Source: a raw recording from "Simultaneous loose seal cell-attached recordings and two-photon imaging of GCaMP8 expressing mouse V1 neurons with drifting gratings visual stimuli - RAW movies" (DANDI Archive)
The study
The authors test jGCaMP8 calcium sensors in layer 2/3 of mouse primary visual cortex, comparing sensor fluorescence with action potentials recorded by a pipette from one neuron in the field.

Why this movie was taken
It is one of many recordings collected across sensors, mice and cells, not chosen for its content. Male mouse 478411, lightly anaesthetized, expresses jGCaMP8f (AAV, synapsin promoter; brighter as calcium rises) in cell bodies and neuropil, about 137 µm deep. Top panel: fluorescence. Bottom panel: dF/F of the same field against each pixel's 25th percentile, black -11.6% to white +93.0%. The pipette-recorded putative pyramidal neuron is about 47% from the left and 55% from the top of each panel. Full-field gratings (0.05 cycles/degree, 1 Hz) drift at 1.8-3.8 s (270 deg), 5.8-7.8 (45), 9.8-11.8 (315), 13.8-15.8 (225), 17.8-19.8 (360), 21.8-23.8 (315), 25.8-27.8 (90) and 29.8-31.8 (360). Acquired at 122 Hz, 20 raw frames averaged per frame (about 0.16 s), so fast transients are blunted; 201 frames, 0-32.8 s, an excerpt. Pixels 0.42 µm. Smoothed; alternate scan lines realigned; motion and bleaching not corrected.

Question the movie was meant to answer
Does fluorescence in the recorded neuron, other cells or neuropil change, when and where, relative to the gratings and the recorded neuron's action potentials?

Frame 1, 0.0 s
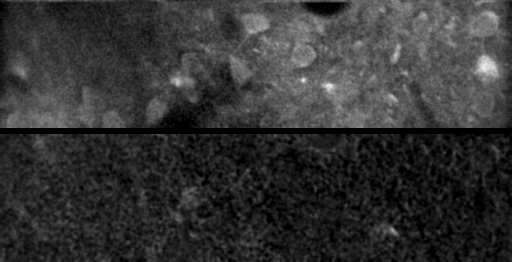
This is a patch of layer 2/3 in mouse visual cortex, where pyramidal neurons and interneurons sit in a felt of dendrites, axons and synapses. Action potentials open voltage-gated calcium channels, and calcium binding brightens jGCaMP8f; spiking therefore reaches the soma signal, while the neuropil pools many fine processes. Several somata appear as rings because the sensor is largely kept out of the nucleus. The very bright, more filled cell toward one edge may express more sensor or hold more calcium; resting brightness alone cannot say which. The dark gaps, which lack sensor, are probably blood vessels, with shadows from vessels above. The recorded putative pyramidal neuron is the wedge-shaped soma beside the central dark area. The gratings will test whether it, its neighbours or the neuropil prefer particular drift directions, with the pipette reporting its spikes.

Now, 1.8 s before the first grating, the network is mostly quiet: dF/F is low and grainy, and the recorded soma does not stand out from it. The exceptions are a short, bright process in the neuropil, probably a dendrite segment, and a faint elevation over a ring-shaped soma to the recorded cell's left. Both suggest spontaneous calcium activity, though slight tissue movement could mimic it at such sharp edges.

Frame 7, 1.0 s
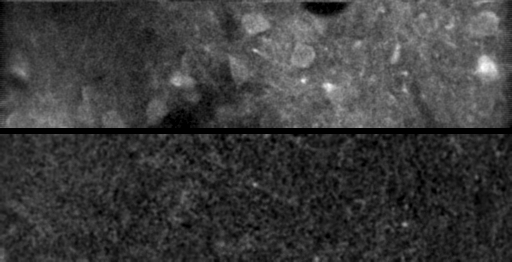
Before any grating, single neurites are active while the network stays quiet. The dendrite-like process flagged earlier brightened sharply at about 0.2 s in both fluorescence and dF/F, then faded over the next few hundred milliseconds and is now at baseline. Nearby sharp-edged structures did not brighten with it, which makes a real calcium transient likelier than movement. Calcium probably entered through voltage-gated channels or NMDA receptors and was then buffered and pumped out. Whether a back-propagating spike or local synaptic input drove it is unclear, because its soma cannot be identified.

A patch of neuropil below the recorded neuron, beside the dark gap, was also active from about 0.2 to 0.5 s. At 0.7 s a thin neurite to the recorded cell's right lit up along its length within one averaged frame, leaving only a small spot now. The separate timing suggests independent sources.

The recorded soma shows no calcium rise, so nothing links these events to its spiking. The ring-shaped neighbour's faint elevation has largely subsided.

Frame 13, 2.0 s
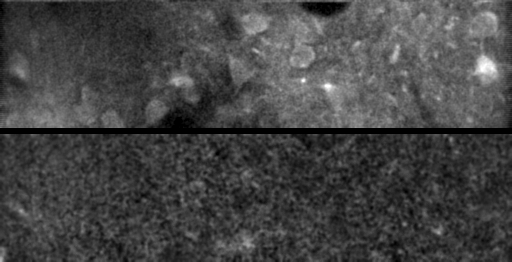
The first grating has been on for only about 0.2 s, and the network has not visibly responded; most activity in this interval preceded it and was therefore spontaneous. The thin neurite to the recorded cell's right became active twice more, lighting along its length at 1.1 s, dimming by about a third, brightening again at 1.6 s and largely gone now. Because the second rise began before the first had cleared, the neurite probably carried trains or bursts of spikes rather than two isolated ones, though dendritic events remain possible.

The neuropil patch below the recorded neuron lit as separate spots at 1.3 s, then as a differently shaped cluster at 1.6-1.8 s, so several processes probably contribute.

The ring-shaped soma above the very bright cell also brightened at 1.3 s and more weakly at 1.8 s, probably from spiking, although the second, rim-weighted signal could include movement. The recorded soma shows no clear rise, despite activity close by.

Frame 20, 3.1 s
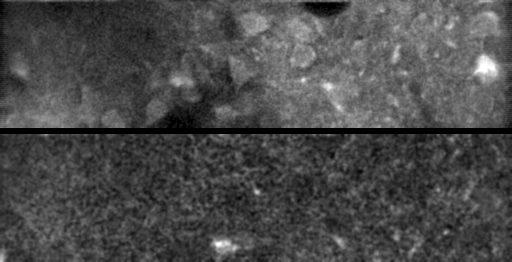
The first grating recruits the neuropil broadly and a few local elements strongly. Neuropil dF/F rises by about 10 percentage points within roughly 0.3 s of onset and stays up, as expected when visual input drives many axons and dendrites together; in mouse V1, neuropil answers gratings more reliably than nearby somata do [PMC5519560]. Blood vessels gain far less, so screen light is an unlikely cause.

The strongest response is in the patch below the recorded neuron. Its calcium rises at 2.1 s, peaks around 2.3-2.6 s, falls by about half at 3.0 s and climbs again at 3.1 s. This patch now looks compact and soma-sized with a short extension, so it may be a cell body rather than only the several processes I proposed. Two rises in one grating could follow its 1 Hz cycle, but the patch's earlier spontaneous activity makes that weak evidence.

Bouton- or spine-sized spots light separately: one beside the very bright cell at 2.1-2.3 s, one near the upper edge at 2.3-2.6 s, and one next to the recorded soma from about 2.6 s. An oblique neurite to that soma's right brightens from 3.0 s. The recorded soma itself rises no more than its surroundings.

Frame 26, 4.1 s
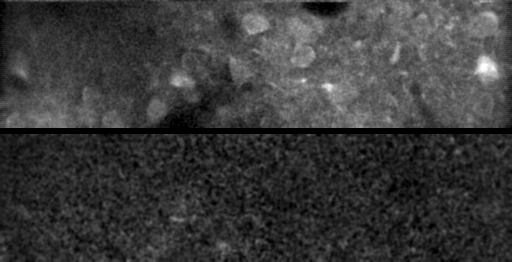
The soma-sized element below the recorded neuron completes a second calcium response to the first grating, as strong as the first, then returns almost to rest. It peaks at 3.3 s, when its short extension also lights, stays high at 3.4 s, and declines through 3.8 s to a faint remnant now. This peak comes about 1 s after the last, strengthening the case for firing once per grating cycle, as simple cells do. Two cycles and its earlier spontaneous activity still leave that tentative. Calcium was falling before the grating ended at 3.8 s, so offset did not start the decay.

The small spot near the upper edge, active at 2.3-2.6 s, brightens again at 3.4-3.6 s. This bouton or dendrite segment therefore also repeats after about one grating cycle, slightly later in the cycle than the soma-sized element. The spot beside the recorded soma and the oblique neurite fade by about 3.4 s. A streak along the far-left cell's edge could reflect calcium or movement.

Neuropil calcium stays raised until the grating ends and then falls back within about half a second, as it should if visual drive sustained it. The recorded soma still shows no clear rise.

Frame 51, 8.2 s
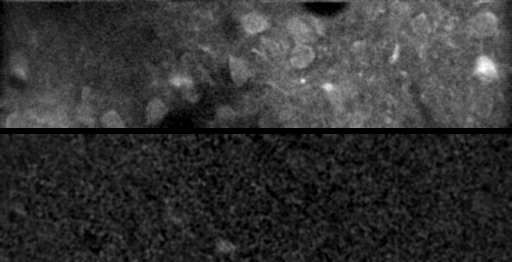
The second grating (45 deg, on at 5.8 s) recruits a new neuron and again raises neuropil activity broadly. A ring-shaped soma up and to the left of the very bright cell is quiet at 5.9 s, bright at 6.2-6.4 s and most of the way back by 6.7 s. Its signal fills the sensor-bearing cytoplasm, so it probably fired a brief burst near grating onset. A short neurite beside it lights too, possibly its own.

The soma-sized element below the recorded neuron responds twice: it peaks at 6.6 s, when a thin process extending from it also lights, drops back by 7.2 s, and is active again from 7.5 s to a peak at 7.9 s. Rises about 1.3 s apart fit the 1 Hz drift less well than during the first grating. It has now been active during two gratings whose axes differ by 45 deg, suggesting broad tuning.

Neuropil signal is low before the grating, higher by about 8 percentage points from roughly 0.3-0.6 s after onset, and falling back after it ends, which supports visual drive. The neurite to the recorded soma's right lit from 5.4 s and along its length at 5.9 s, too early to be a clear grating response, yet that soma still shows no clear rise.

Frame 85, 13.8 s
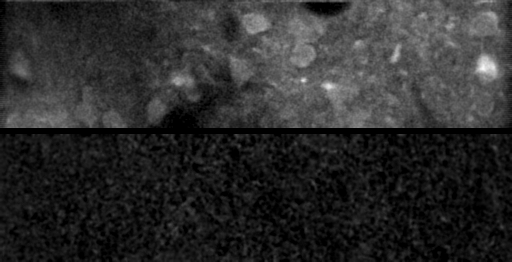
A spontaneous burst fills the gap before the third grating. The dendrite-like process right of the dark gap, active at 0.2 s, turns on at 8.4 s and stays bright until about 9.7 s. The ring-shaped soma left of the recorded cell peaks at 9.0 s, and the neurite to the recorded cell's right and the soma-sized element are active too, so several cells were depolarised without a stimulus.

The third grating (315 deg, 9.8-11.8 s) then drives processes that take turns with the drifting bars. Two small spots light at 10.2 and 11.1 s; an oblique neurite and a bright spot right of the recorded cell peak near 10.7 and 11.8 s. Each set repeats after about one cycle and the two are half a cycle apart, as expected for inputs preferring opposite phases of the 1 Hz drift. Both are nearly silent by 12.3 s.

The ring-shaped soma right of the recorded cell rises at 10.2-10.3 s. One beneath the very bright cell pulses at 10.8-11.0 and 11.8-12.0 s, probably from spiking. The soma-sized element peaks at 11.2 s, then more strongly at 12.1 s, just after offset.

Neuropil rises during the grating and falls afterward. As the fourth grating begins, the field is quiet; the recorded soma has shown no clear rise.

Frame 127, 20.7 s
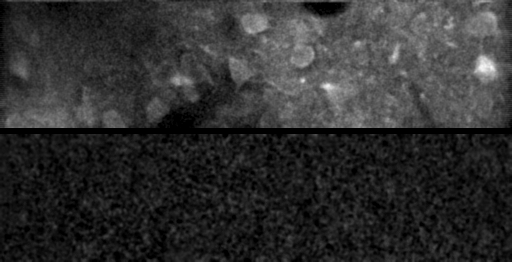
The fourth grating (225 deg, 13.8-15.8 s) drives the strongest somatic responses so far. The soma-sized element switches on within about 0.3 s, roughly doubles its fluorescence and holds a plateau until about 15.7 s; its filled outline and tapering process now mark it as a cell body. The soma beneath the very bright cell ramps up, then jumps at 15.1 s, together with a filled soma at the far left that had been quiet. All three decline from about 15.7 s and are near rest by 16.6 s. Sustained firing here, without a clear 1 Hz rhythm, suggests a well-matched direction for all three.

The fifth grating (360 deg, 17.8-19.8 s) gives a mix. The soma beneath the very bright cell rises from 18.2 s, peaks at 19.0 s and stays elevated through 19.7 s. A bright spot right of the recorded neuron, probably a bouton, spine or dendrite segment, peaks at 18.7 s, is nearly off at 19.2 s and peaks again at 19.5 s, close to the 1 Hz drift. The ring-shaped soma above the very bright cell fires at 18.9 s, and the soma-sized element only briefly at 19.2 s.

Neuropil rises during both gratings and falls after each. The recorded soma shows no clear rise, and the field is now quiet.

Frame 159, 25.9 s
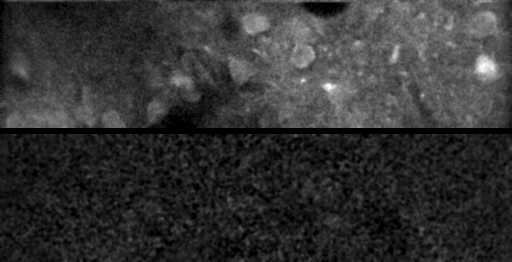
The sixth grating (315 deg, 21.8-23.8 s) repeats the third grating's direction, and several of the same inputs answer again at nearly the same drift phases. The oblique neurite and the bright spot right of the recorded cell peak near 22.8 and 23.7 s, again about 1 and 2 s after onset. One of the two spots that took the opposite phase lights at 22.3 and 23.3 s, half a cycle away. Repetition in two presentations makes phase-locked input the best reading, and chance spontaneous activity a poor one. The soma beneath the very bright cell also pulses at 22.8 and, faintly, 23.8 s, more weakly than before.

The soma-sized element is active from 22.5 s, with its highest peak at 23.5 s, and is at rest by 24.3 s, as expected if it responds reliably but broadly. The compact soma above the recorded neuron is moderately active from 22.5 to 23.0 s, probably from spiking. A short process beside the very bright cell lights at 22.8-23.3 s, and the ring-shaped soma up and to the left of that cell, active during 45 deg, fires briefly at 23.8 s.

Neuropil calcium rises broadly and returns toward baseline by 25.1 s. The recorded soma shows no clear rise. The seventh grating has just begun, and the network remains quiet.

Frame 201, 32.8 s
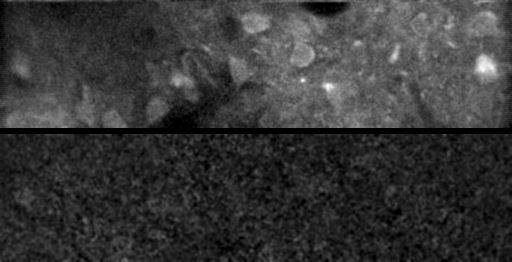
The seventh grating (90 deg, 25.8-27.8 s) is among the weaker stimuli for this field. Neuropil rises modestly, the ring-shaped soma right of the recorded cell is active from 26.6 s, the soma-sized element responds only briefly at 27.2 s, and the ring-shaped soma above the very bright cell fires at 27.7 s, near the end.

The pipette records a single action potential at 28.9 s, about 1.1 s after offset and so probably spontaneous. The recorded soma shows no rise then that stands out from its ordinary fluctuations; averaging over 0.16 s dilutes the brief transient of a fast sensor.

The eighth grating (360 deg, 29.8-31.8 s) repeats the fifth. The bright spot right of the recorded neuron, probably the same bouton, spine or dendrite segment, peaks at 30.8 s, dips by 31.2-31.3 s and peaks again at 31.5-31.7 s. These times after onset nearly match the fifth grating, supporting phase-locked input. The soma beneath the very bright cell now barely exceeds the neuropil, so responses vary between repeats. The soma-sized element is moderately active at 30.2 s and again near 31.0 s.

Neuropil calcium rises and then settles. A spot near the upper edge lit before onset, at 29.5-29.7 s, and a short neurite at 32.1-32.3 s, after offset; both are probably spontaneous, though the latter could be delayed. The field is now quiet.

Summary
In layer 2/3, visually driven synapses bring neurons to threshold, spikes and synaptic input admit calcium, and jGCaMP8f brightens until calcium is cleared. Before the gratings, isolated neurites and a patch below the recorded neuron were active (0.2-1.8 s); another spontaneous burst filled 8.4-9.7 s. Neuropil rose during all eight gratings, on average by about 8 percentage points within 0.4 s of onset and 13 by 1.1 s, falling back within about half a second of offset.

Somata were more selective. The soma-sized element below the recorded neuron was active during every grating, in two pulses at 270 deg (2.3 and 3.3 s) and as a plateau at 225 deg (14.1-15.7 s). The soma beneath the very bright cell was strongest at 225 deg (peak 15.1 s), pulsed at 315 deg (10.8-11.0 and 11.8-12.0 s; weaker at 22.8 and 23.8 s), was sustained at 360 deg (18.2-19.8 s), and barely exceeded neuropil at 45 and 90 deg and at the 360 deg repeat. A far-left soma responded mainly to 225 deg.

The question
Other cells and neuropil clearly change during gratings. Neuropil responds to every direction, individual somata to some, and several small processes at fixed phases of the 1 Hz drift. Blood vessels change far less than neuropil, and lateral movement stays within about 0.15 µm, so neither screen light nor lateral shift explains this; axial movement was not measured.

The recorded neuron fired one action potential, at 28.9 s, between gratings. Its soma rose by about 3-6% during gratings, less than its surroundings, and kept no consistent rise once they were accounted for. No distinct rise marks its spike either. This fits a nearly silent neuron, but a single-spike transient is blunted by the averaging, so the movie cannot test the sensor's single-spike response.

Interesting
1. During both 315 deg gratings, a spot and an oblique neurite peaked about 1 and 2 s after onset, while another spot peaked half a cycle away. This suggests inputs preferring opposite phases, as simple cells do. I am fairly confident of the timing; varying the temporal frequency would test it.

2. The soma beneath the very bright cell responded strongly to 225 deg but hardly to the opposite direction, 45 deg, suggesting direction selectivity. Each came once and 360 deg varied, so many randomized repeats are needed.

3. The soma-sized element is dim at rest and roughly doubles in brightness at 225 deg. It prefers that direction but answers all of them, which could suit an interneuron: PV and VIP cells in mouse V1 are more broadly tuned than pyramidal cells [PMC4460767]. Confidence is low, because mixed processes contributed early; an interneuron label and a z-stack would help.

4. The very bright, filled cell changes by little more than the neuropil. It may overexpress sensor, since GCaMP can accumulate in nuclei and disturb calcium channels [PMC5904127], or simply be unresponsive. A nuclear marker and targeted recording would distinguish these.

